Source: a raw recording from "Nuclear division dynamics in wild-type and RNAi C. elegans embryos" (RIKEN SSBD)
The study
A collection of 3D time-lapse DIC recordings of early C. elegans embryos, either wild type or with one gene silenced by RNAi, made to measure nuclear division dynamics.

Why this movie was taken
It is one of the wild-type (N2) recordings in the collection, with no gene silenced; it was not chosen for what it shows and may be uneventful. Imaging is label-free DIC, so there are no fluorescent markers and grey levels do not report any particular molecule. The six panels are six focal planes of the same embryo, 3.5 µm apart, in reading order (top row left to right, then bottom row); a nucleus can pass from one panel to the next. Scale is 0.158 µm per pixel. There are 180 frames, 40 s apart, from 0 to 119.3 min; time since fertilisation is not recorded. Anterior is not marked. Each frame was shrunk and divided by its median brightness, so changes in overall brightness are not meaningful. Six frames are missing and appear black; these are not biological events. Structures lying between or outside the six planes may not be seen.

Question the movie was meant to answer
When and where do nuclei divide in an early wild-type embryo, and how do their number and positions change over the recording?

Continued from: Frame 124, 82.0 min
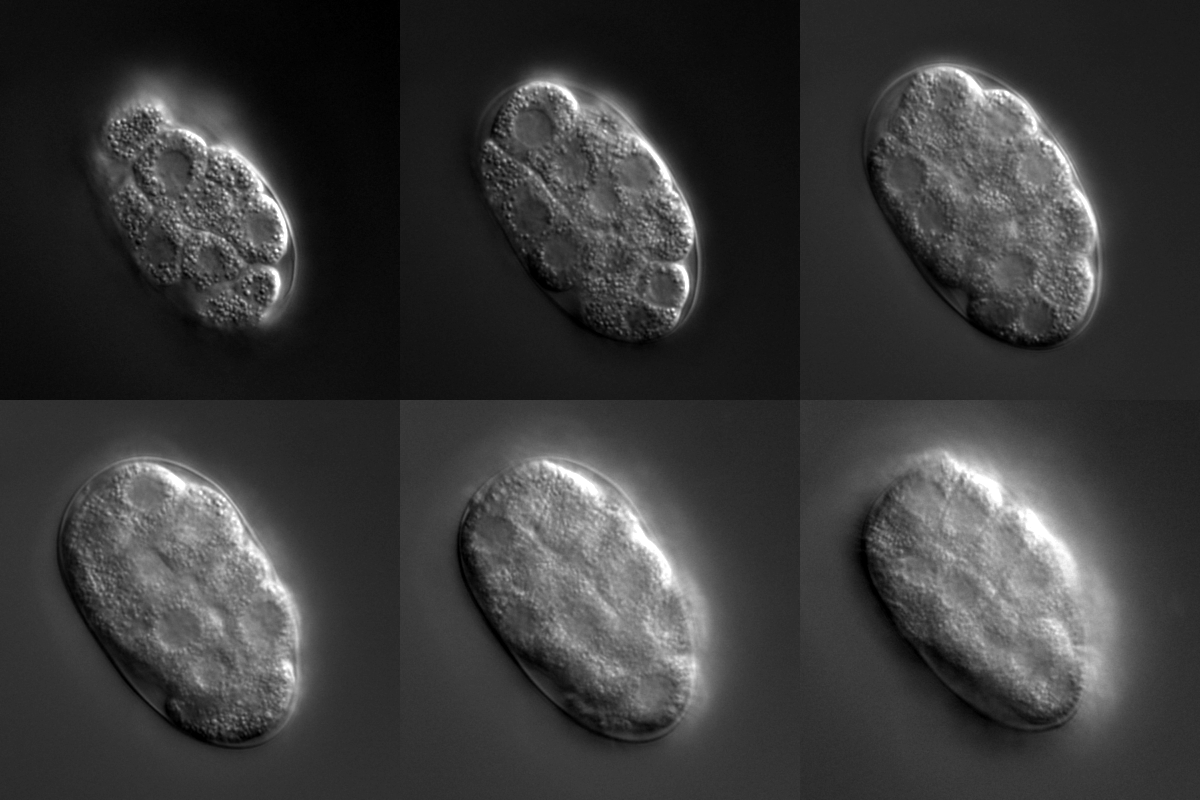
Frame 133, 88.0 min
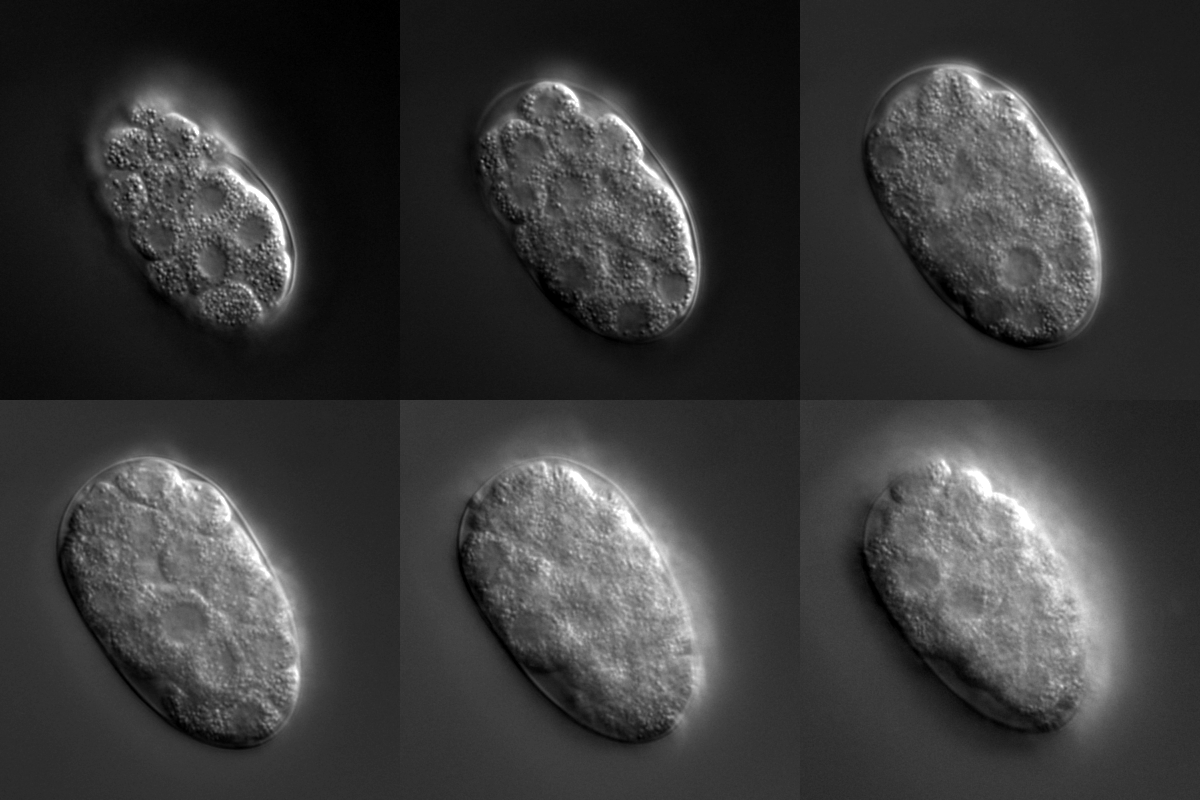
The visible anterior AB-lineage cells have now gone through the lineage's fifth division round, about 24 minutes after the last envelope breakdown, so the cycle has lengthened further. A large anterior nucleus is crisp through 82.6 min, softens by 84.0 min and is only a clear zone by 85.3 min. Surface lobes then narrow and multiply by 86.0–88.0 min as furrows probably partition the cells. Small discs reappear anteriorly by 88.0 min, so some envelopes have probably resealed. If all AB cells divide to give 32, the embryo would approach 44 cells, but overlap prevents counting.

Posterior–dorsal cells keep crisp nuclei throughout; some are probably C descendants, on their slower clock. Two large interior nuclei, probably Ea and Ep, also remain intact in adjoining planes, while the posterior–ventral gap persists. This supports ingression during an extended E interphase, which in other work gains a G2 phase (PMC9641140), although tilting remains possible. The posterior–dorsal lobe flattens and leaves the shallowest plane while a nucleus remains deeper, suggesting that neighbours are tightening over it rather than that it is dividing.

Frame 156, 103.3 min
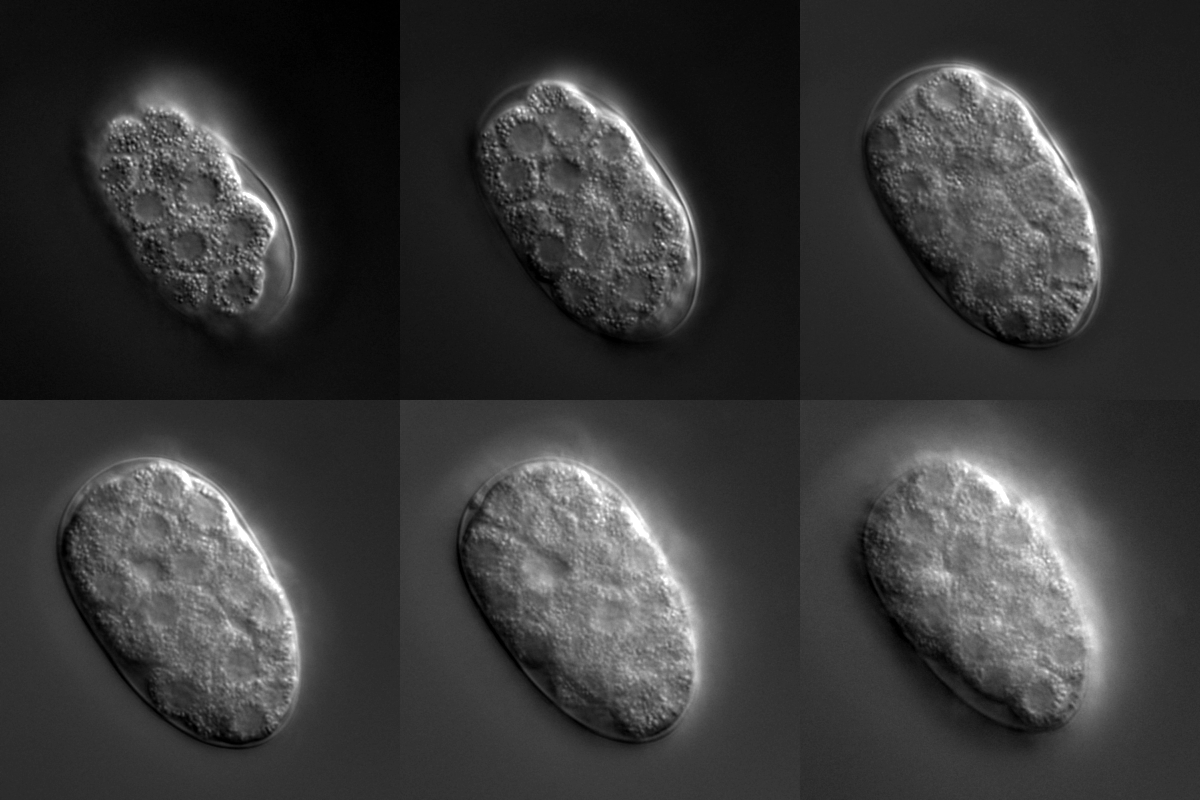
The embryo has returned to interphase after AB's fifth division round, while the interior cells have probably begun dividing on their own schedule. Where the anterior held rounded lobes and faint discs at 88.0 min, distinct nuclei now lie across several planes, so envelopes have resealed and nuclear import is swelling them. No coordinated AB mitosis is apparent about 18 minutes after the last envelope breakdown, as expected from the lengthening cycle.

The two large interior nuclei, probably Ea and Ep, remain recognisable at 91.3 min but have both lost their outlines by 92.7 min, leaving broad clear zones. Smaller discs occupy the interior by 103.3 min. The E daughters have therefore probably divided nearly together, about 40 minutes after E's own envelope breakdown, although movement between planes or displacement by neighbouring cells could contribute.

From 96.0 min the shallow posterior–dorsal cells draw away from the shell, opening a widening fluid gap; at 103.3 min one nucleated cell bulges beside it. Changing cortical tension and tighter packing during gastrulation may drive this, though slight rolling is also possible. The posterior–ventral gap persists deeper, so closure cannot be confirmed.

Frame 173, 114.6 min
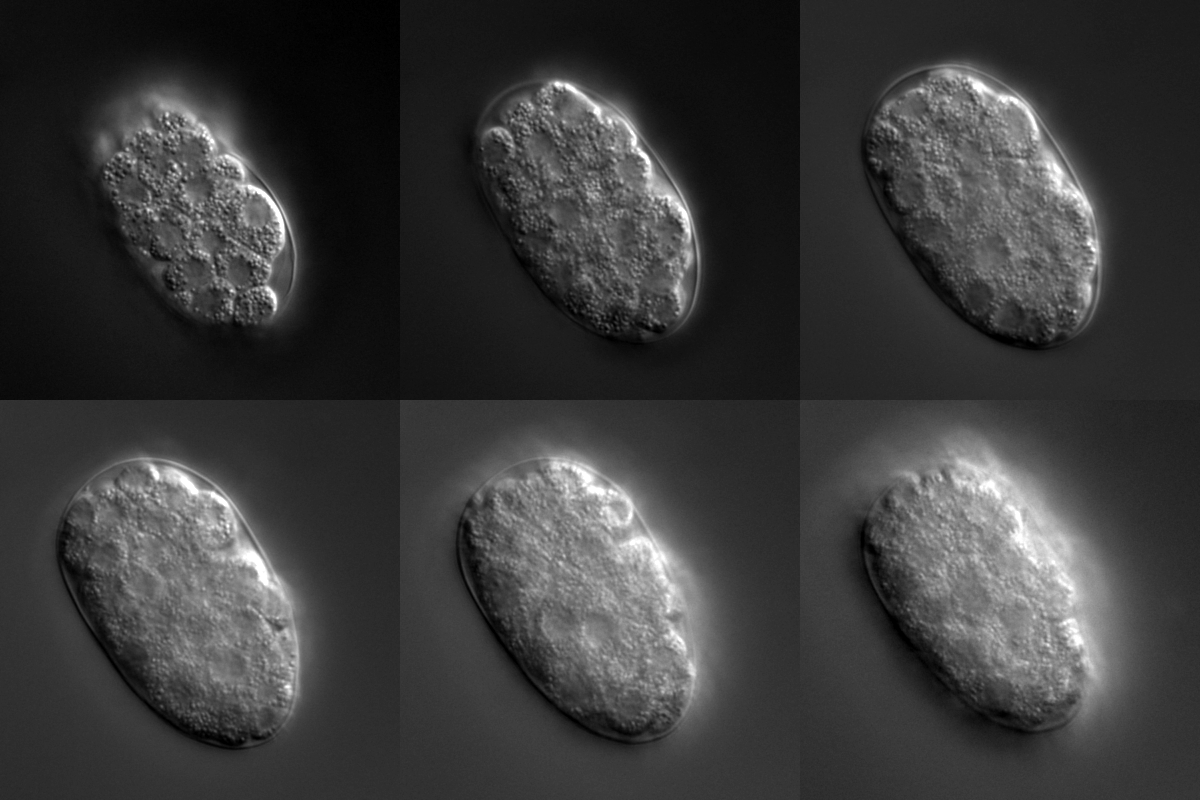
The visible AB-lineage cells have entered their sixth division round, roughly 25 minutes after the previous envelope breakdown. Nuclei remain crisp through 107.3 min, but many soften or disappear across several planes by 109.3–112.6 min, as rounded lobes and sharp clefts appear. By 112.6–114.6 min the anterior and dorsal surfaces are broken into smaller lobes, so cytokinesis is probably under way. Overlap prevents a count, and some softened nuclei may still belong to mitotic cells.

Posterior cells are out of step: a nucleus near the posterior–ventral side stays crisp through the AB mitoses, and shallow posterior–dorsal cells, perhaps C descendants, still hold large nuclei at 114.6 min. Two discs now lie side by side in the deep interior, possibly E-derived, although their ancestry is untraceable here.

The bulging dorsal cell spreads into the gap beneath the shell, partly filling it. The posterior–ventral gap is also less evident, consistent with neighbours covering internalised cells, though tilting could contribute.

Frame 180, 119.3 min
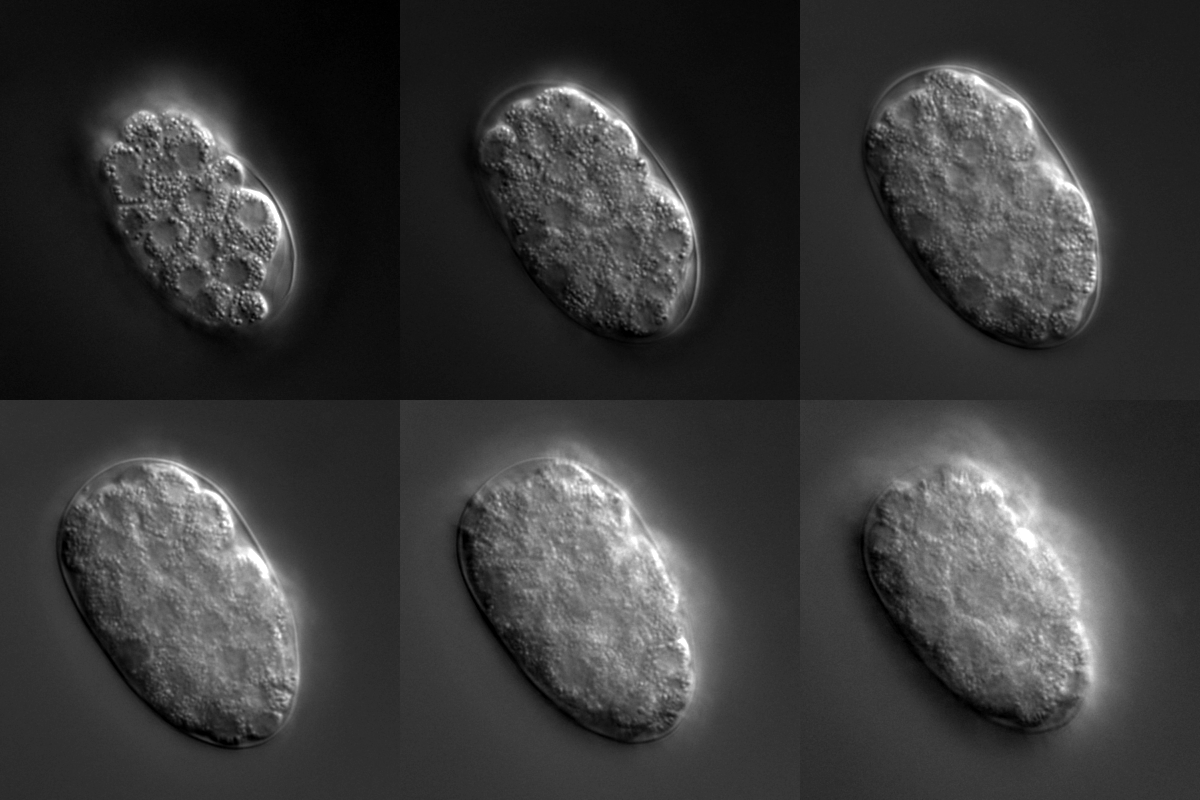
The visible AB-lineage cells have finished their sixth division round and returned to interphase as the recording ends. Where anterior cells held soft clear zones at 114.6 min, small nuclei sharpen through 117.3–118.6 min and are distinct across the shallow planes by 119.3 min, so envelopes have resealed and nuclear import has resumed. If every AB cell divided, there would be 64 AB descendants. With 8 MS, 4 E, 4–8 C, 1–2 D cells and P4, the usual lineage gives about 82–87 cells, or more if MS has divided again; overlap prevents counting.

The two large shallow posterior–dorsal cells, perhaps C descendants, keep their nuclei throughout, so the lineages remain out of step. The cleft beside the more anterior of these cells deepens, and small rounded lobes stand out on either side of the pair, reflecting cortical tension or cell rearrangement rather than a clear division.

The paired interior nuclei fade as a broad clear disc appears in the deepest plane from about 116.0 min. Inward movement, tilting or mitosis could explain this, so their fate remains unresolved.

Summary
The embryo partitions one large cytoplasm by rapid S-phase–mitosis cycles, while polarity, cell contacts and shell confinement determine where divisions fall. Paired pronuclei at 0.0 min lost their outlines by 2.0 min, and an unequal furrow cut the zygote by 5.3 min. AB then divided about two minutes before P1, giving four cells by 20.7 min, skewed within the shell. ABa and ABp divided through the depth around 31–33 min, followed by EMS and P2, making eight cells by 40.7 min. AB descendants divided in near-synchronous waves around 46, 62, 86 and 112 min, the lineage's third to sixth rounds, while the other lineages followed staggered, mostly slower schedules: probable MS daughters around 72 min, both C daughters together around 78 min, and the E daughters around 92 min. After each wave nuclei re-formed as envelopes resealed, and surface clefts relaxed as contacts widened. From about 80 min probable E daughters lay deep beside a posterior–ventral gap, consistent with gastrulation, known elsewhere to use apical myosin constriction. By 119.3 min AB nuclei had returned, in an embryo of perhaps 80–95 cells.

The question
The movie answers this partly: clearly to eight cells, less securely to about 24, and only as division waves afterwards. The zygote's furrow (5.3 min), AB and P1 divisions (18.7–20.7 min), and ABa/ABp, EMS and P2 divisions (31.3–40.7 min) show timing and position well. Nuclei shift from one central pair to an arrangement along the long axis, then across dorsal–ventral and left–right axes. Later they spread through all planes, with some in the interior. Counts of 12 (50.7 min) and 23–24 (66.6 min) rely partly on known lineage, and the final 80–95 almost wholly, because cells overlap and six planes miss some nuclei.

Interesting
1. AB cycles lengthen unevenly: envelope-breakdown intervals are about 14 minutes until the 43-minute wave, then 17, 24 and 25. Shrinking cells could contribute, since in other work AB cycle duration rises moderately as cell volume falls (PMC4309120); depletion of maternal cell-cycle factors could too. I am confident of the slowing, not its cause. Lineaging with histone and PCNA reporters, in embryos of altered size, would help separate these explanations.

2. Around 37–44 min, probable ABpl spreads ventrally and anteriorly while ABal sinks, and E does not sink with it. This may be chiral migration establishing left–right asymmetry; its start, a few minutes after ABp's division, matches the ventral ABpl movement reported elsewhere (PMC6776615). Confidence is moderate, since tilting may contribute and side assignments rest partly on lineage. Membrane and myosin imaging, with acute actomyosin inhibition, could test it.

3. From 96 min posterior–dorsal cells leave the shell; one later bulges into the gap and two large cells keep nuclei through an AB mitosis. Gastrulation forces may reshape this surface. The gap is clear; C identity and mechanism are guesses. Lineage tracing and laser ablation of the ingressing E cells could test the connection.

